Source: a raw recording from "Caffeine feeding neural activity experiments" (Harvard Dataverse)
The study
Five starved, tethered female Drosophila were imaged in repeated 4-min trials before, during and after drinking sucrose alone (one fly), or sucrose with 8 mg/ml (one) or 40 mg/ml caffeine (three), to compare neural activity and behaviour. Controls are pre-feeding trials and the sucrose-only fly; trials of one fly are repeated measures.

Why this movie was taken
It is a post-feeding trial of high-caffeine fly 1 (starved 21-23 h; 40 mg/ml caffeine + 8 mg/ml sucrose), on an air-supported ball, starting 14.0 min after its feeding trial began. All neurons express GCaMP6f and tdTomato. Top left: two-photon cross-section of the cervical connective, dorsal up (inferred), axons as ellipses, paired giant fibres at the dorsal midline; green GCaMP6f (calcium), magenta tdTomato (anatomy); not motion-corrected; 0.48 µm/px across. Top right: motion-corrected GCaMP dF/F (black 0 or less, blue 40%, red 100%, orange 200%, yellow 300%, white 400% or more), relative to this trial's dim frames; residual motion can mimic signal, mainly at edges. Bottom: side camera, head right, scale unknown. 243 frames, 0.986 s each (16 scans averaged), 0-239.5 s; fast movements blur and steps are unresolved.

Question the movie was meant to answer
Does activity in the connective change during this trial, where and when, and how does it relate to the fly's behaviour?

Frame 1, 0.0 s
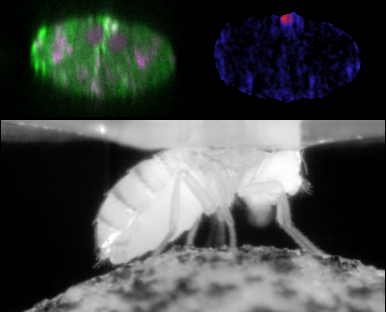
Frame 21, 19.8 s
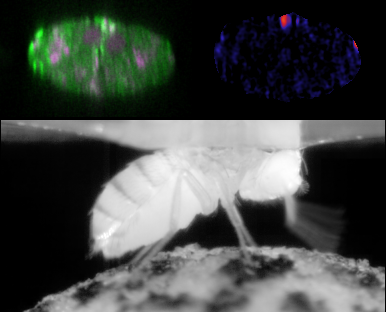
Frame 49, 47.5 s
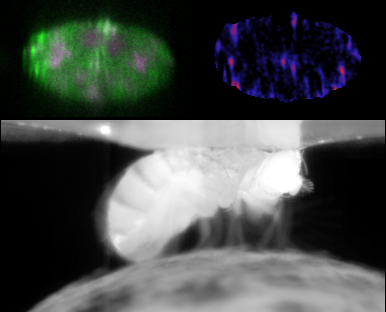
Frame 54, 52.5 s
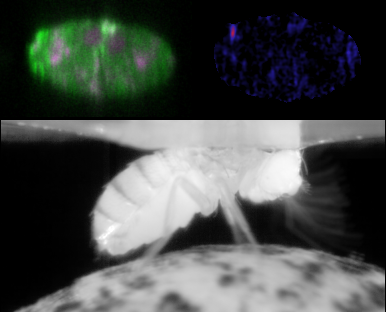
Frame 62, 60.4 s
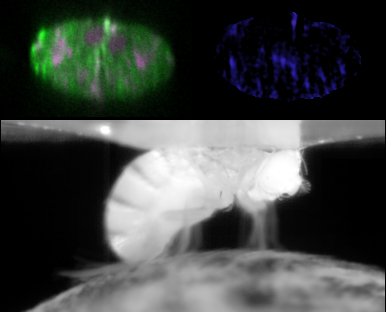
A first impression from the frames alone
Neighbouring dorsal midline axons fire in opposite behavioural states. Seen: one site is bright mainly on a still ball (0, 19.8-20.8, 31.7 and, weakly, 146.5 s). Its neighbour nearer the midline bursts during movement (9.9, 61-65, 74, 99, 106-108, 170, 212.8-215.7, 229.6, 235.5 s). Inference: adjacent fibres may carry a rest or foreleg-related signal and a whole-body movement signal. The still site is intermittent: it is silent during much foreleg sweeping, so it may mark specific events within stillness rather than stillness itself. A lateral image shift between states could make one edge axon look like two, but the movement site also falls silent during vigorous movement.

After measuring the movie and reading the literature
Two neighbouring nerve-fibre sites, only one follows movement
In one recording, two spots about 5 micrometres apart at the top of a fly's neck nerve lit up independently: one flared in 16 bursts, all while the fly moved, and the other flared only about five times, too few to say whether it marks stillness.

The connective carries axons between brain and nerve cord, and neighbouring axons may carry different information. The first reader proposed that two spots at its dorsal midline report opposite states. The spots are separate; the opposition is not established.

The weak side comes first. The still site fired six times, and three of six events start on a ball that is still 30% of the time (p = 0.25). That answer depends on threshold: over 12 choices p runs from 0.01 to 0.25, and the three largest events are all on a still ball. Two of those lie 12 s apart and one began before the recording. Only 3 of 20 still bouts contain a clear event, and 33 of 39 still foreleg-sweeping frames are silent. I had taken frame 76, during vigorous movement, as evidence against rest; a spill test shows that its light could belong to the neighbour, so I drop it. Five events then remain: three still, one nearly still, one moving. Rest-linked firing is therefore possible and unproven.

The two sites are better supported. Registered on tdTomato alone, the mean green rises peak 10 px (about 4.8 µm) apart, with little change in red. The authors' registration puts five of six events at x = 283-284, against 293 for the movement site, and raw frames show a new spot left of the bright midline pair. A fit allowing residual shift and spill still needs the extra spot. Against this, three events peak on the flank of the bright pair in my rigid registration. Averaging 16 scans cannot create a second position but may merge axons.

The movement site is firm within this trial: 16 of 16 bursts start on a moving ball, and 0 of 20 still bouts against 11 of 14 longer moving bouts show a burst. It is silent in 23 of 145 moving frames. The sites are uncorrelated (r = -0.07) rather than exclusive (overlap p = 0.12).

Replication is thin. Fly 3 before feeding, one of five movies opened, has a similar pair, with two of six sparse events on a still ball. Other movies do not repeat it or cannot test it. Cell identity, direction, trigger and any caffeine effect are untested.

The source paper notes walking-linked fluctuations. The nearest result, Aymanns et al. 2022, already reports walking axons throughout the dorsal connective and rest axons near the giant fibres. What remains new is the close pairing in one pan-neuronal trial.

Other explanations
1. The still site is an intermittent rest-linked axon, about 0.27 (raised after). For: the three largest events are on a still ball, r = 0.27, and Aymanns et al. 2022 report rest-encoding axons near the giant fibres. Against: p = 0.25 for all six events at the threshold I used first, clear events in only 3 of 20 still bouts, and frame 193 during movement. Frame 76 is no longer used as evidence against it.

2. One axon displaced by movement to look like two, about 0.05. For: registration fringes, a dip at x about 90, a mean offset of 2.9 px in one axis in still-site frames, and three events peaking at x = 103-105. Against: a fit allowing residual shift of the quiet image plus movement-site spill still needs a blob at the still site (frame 22, 13.0 units; frame 33, 9.8), red changes little, and raw frames show a new spot beside the still-visible pair.

3. The still site carries a foreleg-sweep or proboscis signal, about 0.08. For: sweeping at frames 21-23 and 33-34, proboscis out at frames 1-2. Against: 33 of 39 still sweeping frames silent, correlation 0.14 (p = 0.18); proboscis was not scored.

4. The movement site tracks raised-abdomen posture. Weights 0.40 ball motion, 0.22 abdomen-forward, 0.13 raised (R2 0.31): posture may add to movement but does not replace it. This rival concerns the other site, so it does not share the probabilities above.

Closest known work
PMC9605690 (Aymanns et al. 2022, opened) is nearest: descending axons encoding walking throughout the dorsal connective, and rest-encoding axons medially close to the giant fibres and at the lateral edges, in less consistent places across animals. Same: connective cross-section, behaving flies, walking- and rest-linked axons near the giant fibres. Different: descending neurons only, GCaMP6s, odour context, behaviour classified from 3D pose. Left as new: only the pairing, 4.8 µm apart, of a movement site with a sparse independent site in this pan-neuronal trial; I did not see such a pairing in the passages read.

PMC10076225 (Chen et al. 2023, opened in passages): ascending neurons encode walking, resting, foreleg movements, eye grooming or proboscis extension, in sparse driver lines; no pan-neuronal site to match.

PMC6197219 (Chen et al. 2018, opened in passages): imaging method and walking-linked DNa01 axons; no paired sites in what I read.

PMC9411199 (opened): source protocol, see above.

PMC11446846 (halting circuits): search abstract only, not opened.

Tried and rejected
- One moving axon: rejected by tdTomato registration, raw frames and a fit with residual shift and spill.
- Frame 76 as proof that the still site fires in movement: withdrawn after the spill test.
- Artefact shared with the right edge patch: correlation 0.01 with the still site.
- Saturation: 0.05% of green and 0% of red values.
- Averaging and projection: each frame averages 16 scans, binned and smoothed. This cannot place one source 10 px away, but it can merge nearby axons, hide brief events and blur fast motion; the 16.2 Hz scans were not available. The clipped dF/F panel hides decreases; the raw panel does not.
- Circular-shift correlation for the still site (p near 0): not relied on, since a few large early events carry it.
- Foreleg, abdomen and hind-leg features as the still-site trigger: none significant.
- Not run: non-rigid registration of my own (the authors' optic-flow panel was used), other fly 1 trials, sparse lines, proboscis scoring.
- Two scripts failed and were rerun (18, 26).

